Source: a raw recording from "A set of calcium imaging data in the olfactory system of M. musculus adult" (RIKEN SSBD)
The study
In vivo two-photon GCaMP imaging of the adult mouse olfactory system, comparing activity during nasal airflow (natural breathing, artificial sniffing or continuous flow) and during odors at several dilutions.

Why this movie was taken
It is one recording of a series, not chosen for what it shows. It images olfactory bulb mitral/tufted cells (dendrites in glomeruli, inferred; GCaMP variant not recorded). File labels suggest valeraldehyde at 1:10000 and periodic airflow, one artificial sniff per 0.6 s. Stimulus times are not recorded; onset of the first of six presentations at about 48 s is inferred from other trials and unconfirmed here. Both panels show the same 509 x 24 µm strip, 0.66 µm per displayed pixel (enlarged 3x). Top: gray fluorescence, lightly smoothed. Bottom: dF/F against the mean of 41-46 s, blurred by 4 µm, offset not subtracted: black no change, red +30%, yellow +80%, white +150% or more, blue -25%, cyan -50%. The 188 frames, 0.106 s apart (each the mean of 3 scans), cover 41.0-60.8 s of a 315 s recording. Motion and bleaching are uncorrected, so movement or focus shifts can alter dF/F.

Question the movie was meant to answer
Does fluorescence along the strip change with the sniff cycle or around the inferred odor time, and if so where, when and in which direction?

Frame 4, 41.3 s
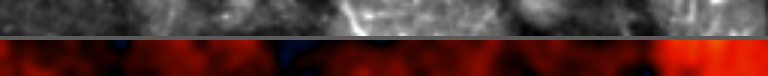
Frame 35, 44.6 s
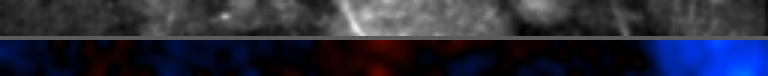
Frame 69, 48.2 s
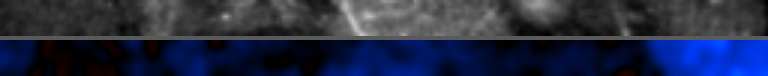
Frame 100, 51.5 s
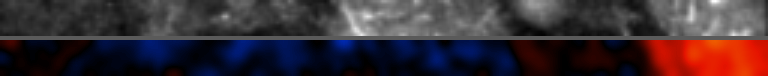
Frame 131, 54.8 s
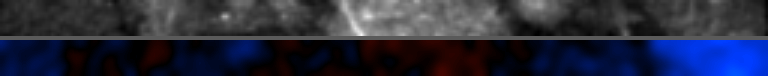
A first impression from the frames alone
Central glomerulus loses its airflow peaks for two sniffs while domains on both sides surge. Seen: the central tufts reach only about their mean at the two expected peaks (49.3 and 49.9 s) and dip to about 35% below, while neighbours across sharp borders rise 40-50%. The kymograph shows positive peaks in every other sniff and none in these two. The first frames after onset are described in the notes; the sheets show the opposite signs at 49.5 and 50.0 s. Known: short-axon and periglomerular cells can inhibit neighbouring glomeruli, and suppression can accompany excitation (PMC11908152). Inference: either lateral inhibition, or an odor that reduces firing of this glomerulus's own airflow-driven axons. The movie cannot separate them, and it is a single unmarked event.

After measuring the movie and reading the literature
Airflow pulses weaken beside odor-excited brain areas
In one recording, probably as a weak odor arrived, one unit of a mouse's smell center lost most of the pulse it shows with each puff of air, for two puffs, while areas on both sides lit up; a second unit weakened less, and the cause was not tested.

What could not be tested comes first. This is one event in one movie, with no blank trial, flow trace, sensory-axon recording or inhibition block. The mechanism is therefore untested, and even the odor and its onset are inferred.

What is seen is solid. Fluorescence follows each artificial sniff, period 0.599 s. The central glomerulus normally peaks at 0.35+-0.05 above baseline, but reaches only +0.02 and -0.03 in two consecutive sniffs (49.3 and 49.8-49.9 s) and returns to 0.30 in the next. The loss is 8.6 and 10.4 noise SDs, never beyond 2.6 elsewhere, and is present in 49 of 49 columns in both sniffs. Flanking domains meanwhile peak near +1.1 and +0.96, about twice what the reader read from later frames. A mild residual loss continues into the third sniff.

The effect is not private to the center. The far-right glomerulus, beyond an excited domain, falls from 0.50+-0.06 to 0.24 and 0.34 in 30 of 30 columns. The center loses 0.73 then 0.74 of its airflow amplitude; the right one 0.47 then 0.27. A small strip left of center is also low, but starts before the event and outlasts it, so I do not count it.

Motion and focus do not explain this. Gain loss would not give opposite signs, though the dark gap dims slightly in the second sniff and again later. Averaging three scans blunts peaks and hides onset order but cannot erase two peaks 0.6 s apart.

The best reading, by inference, is an ordinary odor-evoked suppressive response made visible by a strong airflow-driven baseline. Inhibition from excited glomeruli fits the timing and known physiology (PMC12236928). Against it, the right glomerulus falls no later than the excitation begins, the center recovers while one neighbor is still raised, and a later, smaller surge on the left leaves the center unchanged. An odor that quiets the receptor neurons themselves fits almost as well. A dip in nasal flow is less likely: the center's gain goes from 0.55 to 0.50 while the right one goes from 0.66 to 0.80, but unequal flow thresholds could rescue it.

The nearest opened paper, PMC11908152, already shows M/T glomeruli suppressed alongside excited ones; PMC6597857 shows inhalation-linked suppression. What remains is a sniff-by-sniff measurement of one example. The probable source, Iwata et al. 2017, could not be opened. Aligning all six presentations with blanks and a flow record is the next step.

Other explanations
1. Odor directly quiets the receptor neurons feeding C and E (about 38%). FOR: the loss is of airflow-driven peaks, begins about as early as the excitation, and C loses the same fraction twice (0.73, 0.74). AGAINST: nothing decisive; untested without axon imaging.
2. Brief nasal-flow dip at valve switching (about 12%). FOR: C and E fall in the same two sniffs; no flow trace exists. AGAINST: a common dip should move both together, but from first to second sniff C's gain goes 0.55 to 0.50 while E's goes 0.66 to 0.80 (other sniffs 1.00+-0.05 and 1.00+-0.03). Unequal flow thresholds could still rescue it. Phase changes are small but outside usual spread: C 108 versus 114+-3 deg, E -162 versus -167+-2.
3. Focus, motion or gain artefact (about 4%). AGAINST: no lateral shift, fine structure in C and E as in normal sniffs, opposite signs in the same frames. FOR: slight gap darkening in sniff 2; no calcium-insensitive channel.
4. Chance or arousal change (about 2%). AGAINST: z below -8 in two consecutive sniffs, none below -2.6 elsewhere in C.

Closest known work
Nearest: PMC11908152 (passages opened): two-photon calcium imaging of M/T glomeruli in awake mice; excitation and suppression occur together and suppression grows with excitation. Same: suppressed glomeruli alongside excited ones. Differs: concentration series rather than loss of individual airflow-driven sniff peaks. Left as new: only the sniff-by-sniff numbers of one event.
PMC6597857 (passages opened): artificial inhalation; odor-evoked inhalation-linked suppression in 9% of MC-odor and 2% of superficial tufted-odor responses, and its detection depends on baseline activity. Same kind; differs: cells, 0.25 Hz.
PMC12236928 (passages opened): responsiveness of M/T cells drops after about 30 ms of background odor, for over 180 ms, attributed to other glomeruli. Supports bulbar inhibition; differs: optogenetic probe, no airflow rhythm.
PMC13116878 (passages opened): basal glomerular activity partly driven by airflow, allowing odors to act by graded decreases. Differs: slow basal calcium.
PMC7335155 (passages opened): receptor-neuron antagonism in mixtures; mentions inhibitory responses in glomeruli and OSN bodies, cites Inagaki et al. 2020. Supports the peripheral rival; differs: odor-odor interactions.
PMC3027679 (passages opened): stopping nasal airflow abolishes respiration-related slow LFP rhythm in rat bulb. Relevant to the flow-dip rival.
PMC3610170 (passages opened): nothing closer found.

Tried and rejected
Suppression private to C: rejected, E falls too. A fixed fraction per glomerulus: rejected for E. Strip m as a third suppressed region: dropped, not time-locked and mainly in its top half. Common-scale flow dip: disfavored, C and E gains move in opposite directions between sniffs. Sideways shift: none. Focus: fine structure normal. Dark gap as proof of constant gain: weakened; opposite signs carry that argument. Surge in A as sufficient cause: not supported at frame 124. Averaging or excerpting: each frame is the mean of 3 scans (0.106 s), which hides onset order and blunts peaks but cannot create two missing 0.6 s peaks; the 4 um blur and 41-46 s baseline affect the color panel, while my numbers use the lightly smoothed gray panel and a template from other sniffs. The excerpt leaves one event. Sources not retrieved: Iwata 2017, Economo 2016.

